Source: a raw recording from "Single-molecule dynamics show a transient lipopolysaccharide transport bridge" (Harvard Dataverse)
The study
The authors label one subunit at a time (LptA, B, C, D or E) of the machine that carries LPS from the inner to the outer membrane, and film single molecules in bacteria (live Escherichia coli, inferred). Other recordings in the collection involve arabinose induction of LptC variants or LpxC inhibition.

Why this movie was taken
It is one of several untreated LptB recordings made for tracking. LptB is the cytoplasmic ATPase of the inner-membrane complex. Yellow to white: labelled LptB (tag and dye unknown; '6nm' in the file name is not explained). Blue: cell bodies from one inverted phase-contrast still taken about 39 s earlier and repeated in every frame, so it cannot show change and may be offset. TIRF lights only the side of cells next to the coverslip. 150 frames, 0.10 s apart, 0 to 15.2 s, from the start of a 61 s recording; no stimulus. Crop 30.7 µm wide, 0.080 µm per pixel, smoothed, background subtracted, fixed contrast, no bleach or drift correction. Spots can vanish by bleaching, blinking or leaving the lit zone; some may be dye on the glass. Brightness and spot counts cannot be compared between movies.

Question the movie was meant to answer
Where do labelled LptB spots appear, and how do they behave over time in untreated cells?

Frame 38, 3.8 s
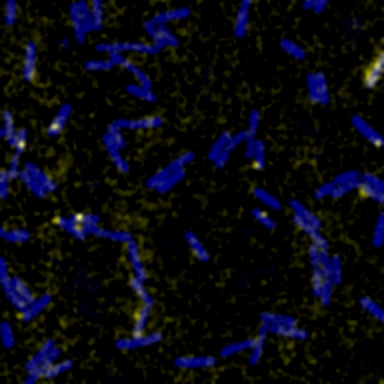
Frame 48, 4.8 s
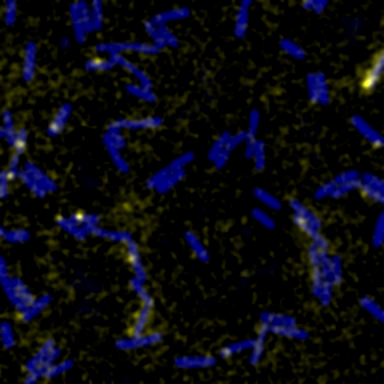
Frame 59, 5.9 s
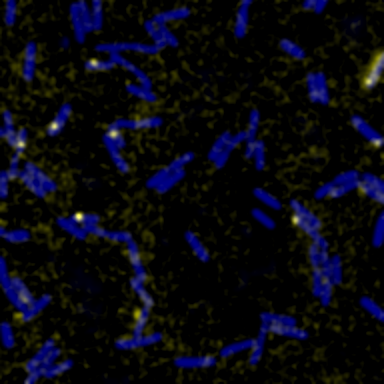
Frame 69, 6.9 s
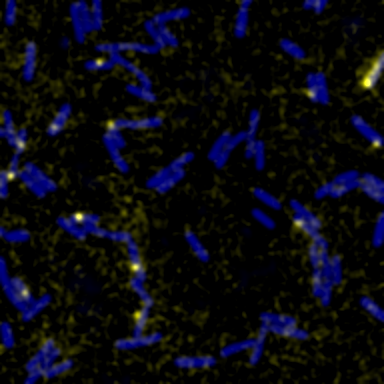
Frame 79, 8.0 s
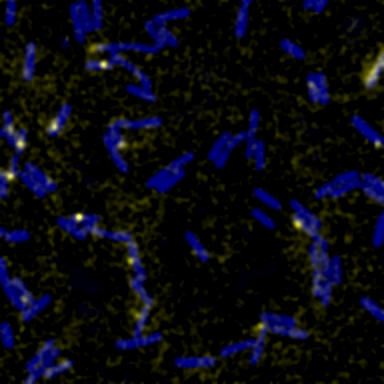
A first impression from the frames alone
LptB passes from moving to held, and the new dwell outlasts the movie. In the frames, a spot lit from about 2.2 s moves about 0.5 µm between 2.6 and 3.1 s. It then appears at one place in every later panel to 15.2 s, about 12 s in all, with only mild dimming. From established knowledge, free membrane diffusion even at 0.01 µm²/s would typically spread about 0.7 µm in 12 s. I infer a change of state: an inner-membrane LptB complex caught by a bridge or another immobile partner. This is the clearest mobile-to-held switch here, and the hold lasts much longer than most dwells in the field. A second molecule lighting at the new site as the first is lost remains possible.

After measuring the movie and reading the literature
A wandering LptB spot becomes fixed and stays
In one bacterium a glowing LptB spot appears, shifts about half a micrometre and then stays put for at least 11 seconds; this looks like one molecule being caught, but a second molecule nearby is not ruled out and what would hold it was not tested.

What could not be tested comes first. Bridge capture needs LptA- or LptD-depleted cells, a bridge marker and the remaining 46 s; none was available. The test for one or two molecules was run and came out split.

LptB is the ATPase that drives LPS out of the inner membrane. If its complex docks on a bridge fixed to the outer membrane, a wandering spot should stop. In this movie one spot does so. It lights at 2.1 s, stays about 0.6 s, shifts 0.53 µm, mostly at 2.8-3.2 s, and settles by about 3.7 s. It is then held to the end of the clip, about 11.4 s, a lower limit. Its mean-square displacement is flat from 0.1 to 5 s, so what motion remains is measurement noise. It does not dim. Drift at the switch is at most 0.1 px against a 6.6 px shift.

Is it one molecule? The held brightness (168) matches that before the move (173). A fully lit fixed emitter at the final site is rejected in frames 24-28 and 30 and disfavoured in 35-36. But two emitters fit better in 32 and 34, and a dimmer fixed emitter does slightly better in 29, 31 and 33. Frames 31-37 are about 30% too bright, which I found in only 1 of 12 held spots, a crowded one. The reader's refutation test is thus partly met. Chance proximity of a bright spot is low, 4.9%. I give one molecule 60%, two 35%.

How general is it? A convincing gradual arrival occurs in 1 of 3 other LptB movies. A second candidate failed on close viewing, a third is ambiguous, and the LptD call was a saturated blob. So two events were seen in four LptB movies; no rate is claimed. The long hold is ordinary: eight holds of at least 3 s in this movie, median 8.4 s.

What is seen is a shift followed by a hold. What held it is untested: a bridge, a cell end, crowding or another partner would look alike.

The record names a source paper whose title states a transient bridge, but its text could not be opened. From memory, it reports bridge states of 5-10 s. The nearest paper I opened, on TonB and FepA, shows confined motion of single envelope proteins. Searches found no other open paper on Lpt tracking in cells. Only this individual track is left as new. It is a useful illustration, no more.

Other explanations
(1) Two molecules, a mobile one (frames 22-37) and another that lights or arrives at the final site around frames 29-32, the first then being lost: about 35%. For: excess brightness of 31-37, tails towards the old site (30, 32, 33, 34), better two-emitter fits in 32 and 34, amplitude falling at 38 as the position settles. A tracker links such pairs: two LptB calls and one LptD call failed by eye. Against: frames 30, 35, 36; and chance proximity is low, since a bright spot sits within 0.56 µm of an in-cell pixel for most of a 0.6 s window in 4.9% of cases (that figure is an average over cells, and this cell cluster has several spots). The site is near a contact of two cells and the still is offset by 1-2 px; if the two positions lie in different cells, this rival wins. (2) One molecule held by a cell end, crowding or another immobile partner, not a bridge: about 25%; nothing here separates it from a bridge. (3) Dye on the glass: unlikely, since the spot lies in a cell outline and appears to arrive by moving, though the still is 39 s old; about 3%. (4) Stage or cell movement: stage excluded, block drift at most 0.1 px against a 6.6 px shift. (5) Noise: excluded; held amplitude is about 7 times its frame-to-frame SD.

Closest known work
Nearest paper that I could open: PMC5147803 (passages read), single TonB and FepA molecules in live E. coli membranes: confined diffusion (radius 0.27 and 0.18 µm). Same: single envelope proteins tracked, restricted motion. Different: another machine; in the passages read, no mobile-to-held switch. PMC10842706 (source paper; tried, could not be opened): same proteins and movies; by title and recall it covers the same idea, so it is probably the true nearest. PMC8120034 (abstract only): static and mobile fractions of SRP in Shewanella. PMC12498426 and PMC11458178 (opened): in-vitro Lpt work citing the source paper. PMC13742822 and PMC12738788 (opened, no match). Left as new: only this individual track, which is not a new kind of behaviour.

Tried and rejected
First draft claimed 2 of 3 other LptB movies; close viewing removed 1895-022. First tracking run detected 125 spots per frame, mostly noise, and crashed on the grey movie; a higher threshold recovers the target at both settings. 'Mild dimming': none. 'Clearest switch here': the only other call, (10,175), frames 30-98, goes dark repeatedly, so the claim stands only as 1 of 2. 'Much longer than most dwells': 8 holds of 3 s or more in this movie, median 8.4 s, several cut off by the clip, two others reaching its end; not exceptional. Aperture flux ratio (up to 2.8) not used as proof of doubling because the baseline from frames 1-20 is unreliable. Fully free two-emitter fit is not decisive: noise gives second amplitudes of 30-115 later. A second control position, (77,244), missed its spot. Excerpting and processing: the 150-frame excerpt makes the hold a lower limit; smoothing, 2x enlargement and clipping alter amplitudes and blend close emitters, so they could hide a second emitter, but they cannot create a 0.53 µm shift while the neighbour stays fixed. There is no projection or frame averaging in the movie; each frame integrates 0.1 s.

